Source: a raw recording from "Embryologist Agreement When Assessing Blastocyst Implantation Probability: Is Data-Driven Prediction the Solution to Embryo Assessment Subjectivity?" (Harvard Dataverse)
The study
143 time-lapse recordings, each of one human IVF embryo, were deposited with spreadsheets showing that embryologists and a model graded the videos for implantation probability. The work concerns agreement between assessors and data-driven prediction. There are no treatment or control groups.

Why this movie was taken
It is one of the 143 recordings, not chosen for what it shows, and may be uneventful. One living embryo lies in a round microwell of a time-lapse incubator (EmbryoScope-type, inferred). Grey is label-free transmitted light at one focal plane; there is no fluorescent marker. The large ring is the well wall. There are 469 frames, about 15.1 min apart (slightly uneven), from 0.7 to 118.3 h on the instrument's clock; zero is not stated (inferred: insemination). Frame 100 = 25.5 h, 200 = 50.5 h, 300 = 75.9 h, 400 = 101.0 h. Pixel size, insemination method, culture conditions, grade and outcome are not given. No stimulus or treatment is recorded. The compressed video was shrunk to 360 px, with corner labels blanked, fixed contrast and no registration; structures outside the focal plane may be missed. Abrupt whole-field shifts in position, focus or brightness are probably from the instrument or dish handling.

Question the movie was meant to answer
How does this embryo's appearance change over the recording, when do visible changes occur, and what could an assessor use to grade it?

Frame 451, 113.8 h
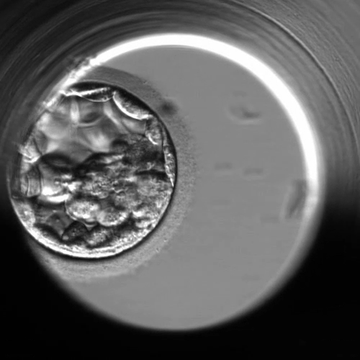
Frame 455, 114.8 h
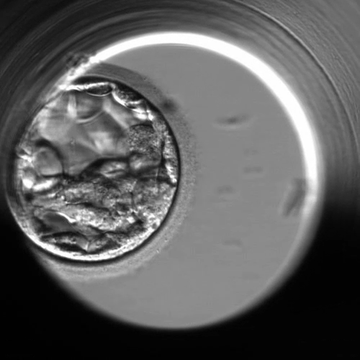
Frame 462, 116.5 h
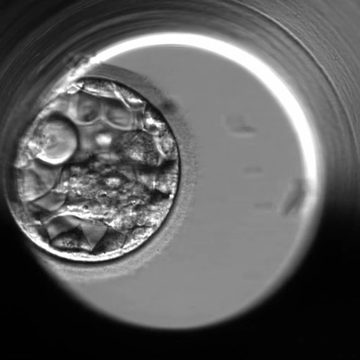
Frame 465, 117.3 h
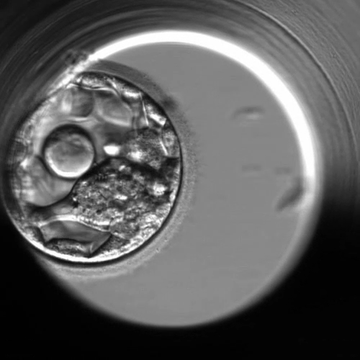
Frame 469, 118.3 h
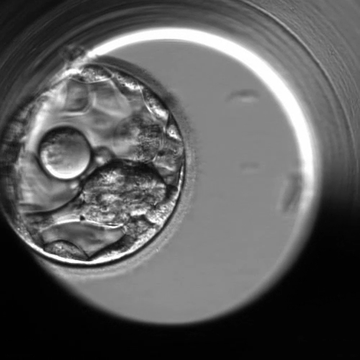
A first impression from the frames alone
A smooth, mostly clear sphere forms inside the blastocoel and moves away from the wall. A dome at 114.8 h becomes a near-complete sphere with granules on its wall side by 116.5 h. By 117.3-118.3 h it lies away from the wall with a sharp rim, no visible granular base and little further growth. The sequence of base, swelling, loss of the base and stable size suggests a very large inward bleb or vacuolated cell that may have pinched off. Inward release of a fluid-filled body by probable trophectoderm is not explained by ordinary expansion. A tether outside the focal plane remains possible.

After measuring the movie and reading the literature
Clear round body appears in a human blastocyst's cavity
In one human IVF embryo on day 5, a smooth round body with roughly one twentieth of the zygote's volume comes into view in the fluid cavity at close to its full size, rather than swelling up from a small bubble; whether it is a cell, and whether it is free, cannot be told from one focal plane.

What could not be tested comes first: with one focal plane and no stain, neither attachment, depth nor cell identity can be decided.

Late on day 5 this embryo is an expanding blastocyst. In 13 of 13 frames from 457 to 469 a smooth, sharply outlined round body lies in the image of the fluid cavity, beside the central mass. It is not drift, since the well moves at most half a pixel through frame 467, and its outline scores 15-19 where the best other position scores 11-12 (frames 451, 454, 458, 466).

The first reader saw a dome swelling into a sphere. Its radius is 25-26 px at 450-455, 24.5-25.5 at 457-463 and 26-27 at 464-469. That rules against growth from a small dome, though a volume rise of up to a third late on is not excluded. An outline of this size is already the best fit at 451-454, narrowly at 447, and is lost in background at 445. That it is one object through the fast shift at 455-456 is inference.

Its movement is real but smaller than it looks. The near edge shifts about 10 px away from the well wall between 457-463 and 464-469. The gap to the fitted outline first falls from 30 to 19 px, then rises to 47, but the last rise is inflated by extrapolation. It therefore need not have come from the wall layer. The embryo contracts about 4% between 455 and 457, yet the body had already moved at 455, so the contraction is not shown to be the cause. Wall-side granular texture halves, then partly returns at 467 and 469, consistent with rotation or focus.

Its shading matches the zygote's, dark above and bright below, which argues against a watery vacuole, although no low-index control was measured. Its volume is about 5-6% of the zygote's. A rounded cell is the best reading (50%); a still-attached wall cell (25%) and a pinched-off bleb (18%) remain open.

None of three other movies shows a large smooth body in the cavity. Two show smaller round ones, and one shows a large attached pale wall cell of similar width, which supports the attached-cell rival. The record is silent, and the paper could not be opened. The nearest paper opened, PMC9627164, concerns intracellular vacuoles on days 3-4; others concern cells expelled outward and vesicles on blastocoel strings. Loose and degenerating cells in blastocysts are familiar (established knowledge). What is left as new is one example, of modest interest.

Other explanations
1. Trophectoderm cell still attached and bulging inward, with its contact out of plane: about 25%. For: clear wall cells seen elsewhere in this embryo; a large attached pale wall cell in IHGN_482. Against: complete rim and a widening gap, though the gap is inflated by the outline fit.
2. Anucleate bleb that pinched off (first reader's idea): about 18%. For: smooth, spherical, granules at one side first. Against: no inflation phase measured; no stalk or scission seen, but neither could be seen out of plane.
3. Watery vacuole or separate fluid pocket: about 5%. For: clarity. Against: shading sign, without a low-index control.
4. Imaging artefact: about 2%. The object persists in 13 of 13 frames and the well is still through 467. Single-plane imaging can, however, superimpose a body lying above or below the cavity, and focus change can mimic emergence and loss of granules; compression and shrinking from 500 to 360 px can smooth fine texture. None of these would make the rim itself.

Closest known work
Nearest opened: PMC9627164 (passages read): vacuoles in human embryos on days 3-4 by time-lapse, near-circular refractive cytoplasmic inclusions, said to arise from oocyte to blastocyst stages. Same: round smooth body in time-lapse. Differs: inside cells, earlier, not in the blastocoel.
PMC10310642 (passages read): arrested cells and debris left in the zona at hatching. Same: cells leaving the embryo proper. Differs: outward, not into the cavity, not followed in time.
PMC10366360 (passages read): vesicle-like bodies moving on strings across the human blastocoel. Differs: string-bound transport; no large sphere in the passages read.
PMC7539487 (keyword search only, a check, no match for blastocoel, cavity or perivitelline; abstract): expelled debris.
PMC9366165 (keyword search) and PMC7813684, bovine (keyword search): no match.
Left as new: only one time-lapse example of a large smooth body coming into view in a human blastocoel at near-full size.

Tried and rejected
Swelling from a small dome: not supported by radius, though modest growth is not excluded. Contraction as trigger: onset of motion precedes it. Unsigned circle fit: jumped between rims (r 17-27), replaced. Zygote controls in checks: search box or circle misplaced, or locked on the zona; all discarded, and the profile and overlay in a check used instead. Outline fits at 467-469 failed; several rays in a check mistrack in single frames (e.g. 451, 457, 461, 465, 468). The OYBM_756 shading crop was misplaced and is not used. Outline at 445 or earlier does not beat background. Literature searches covered titles and abstracts of open papers only.

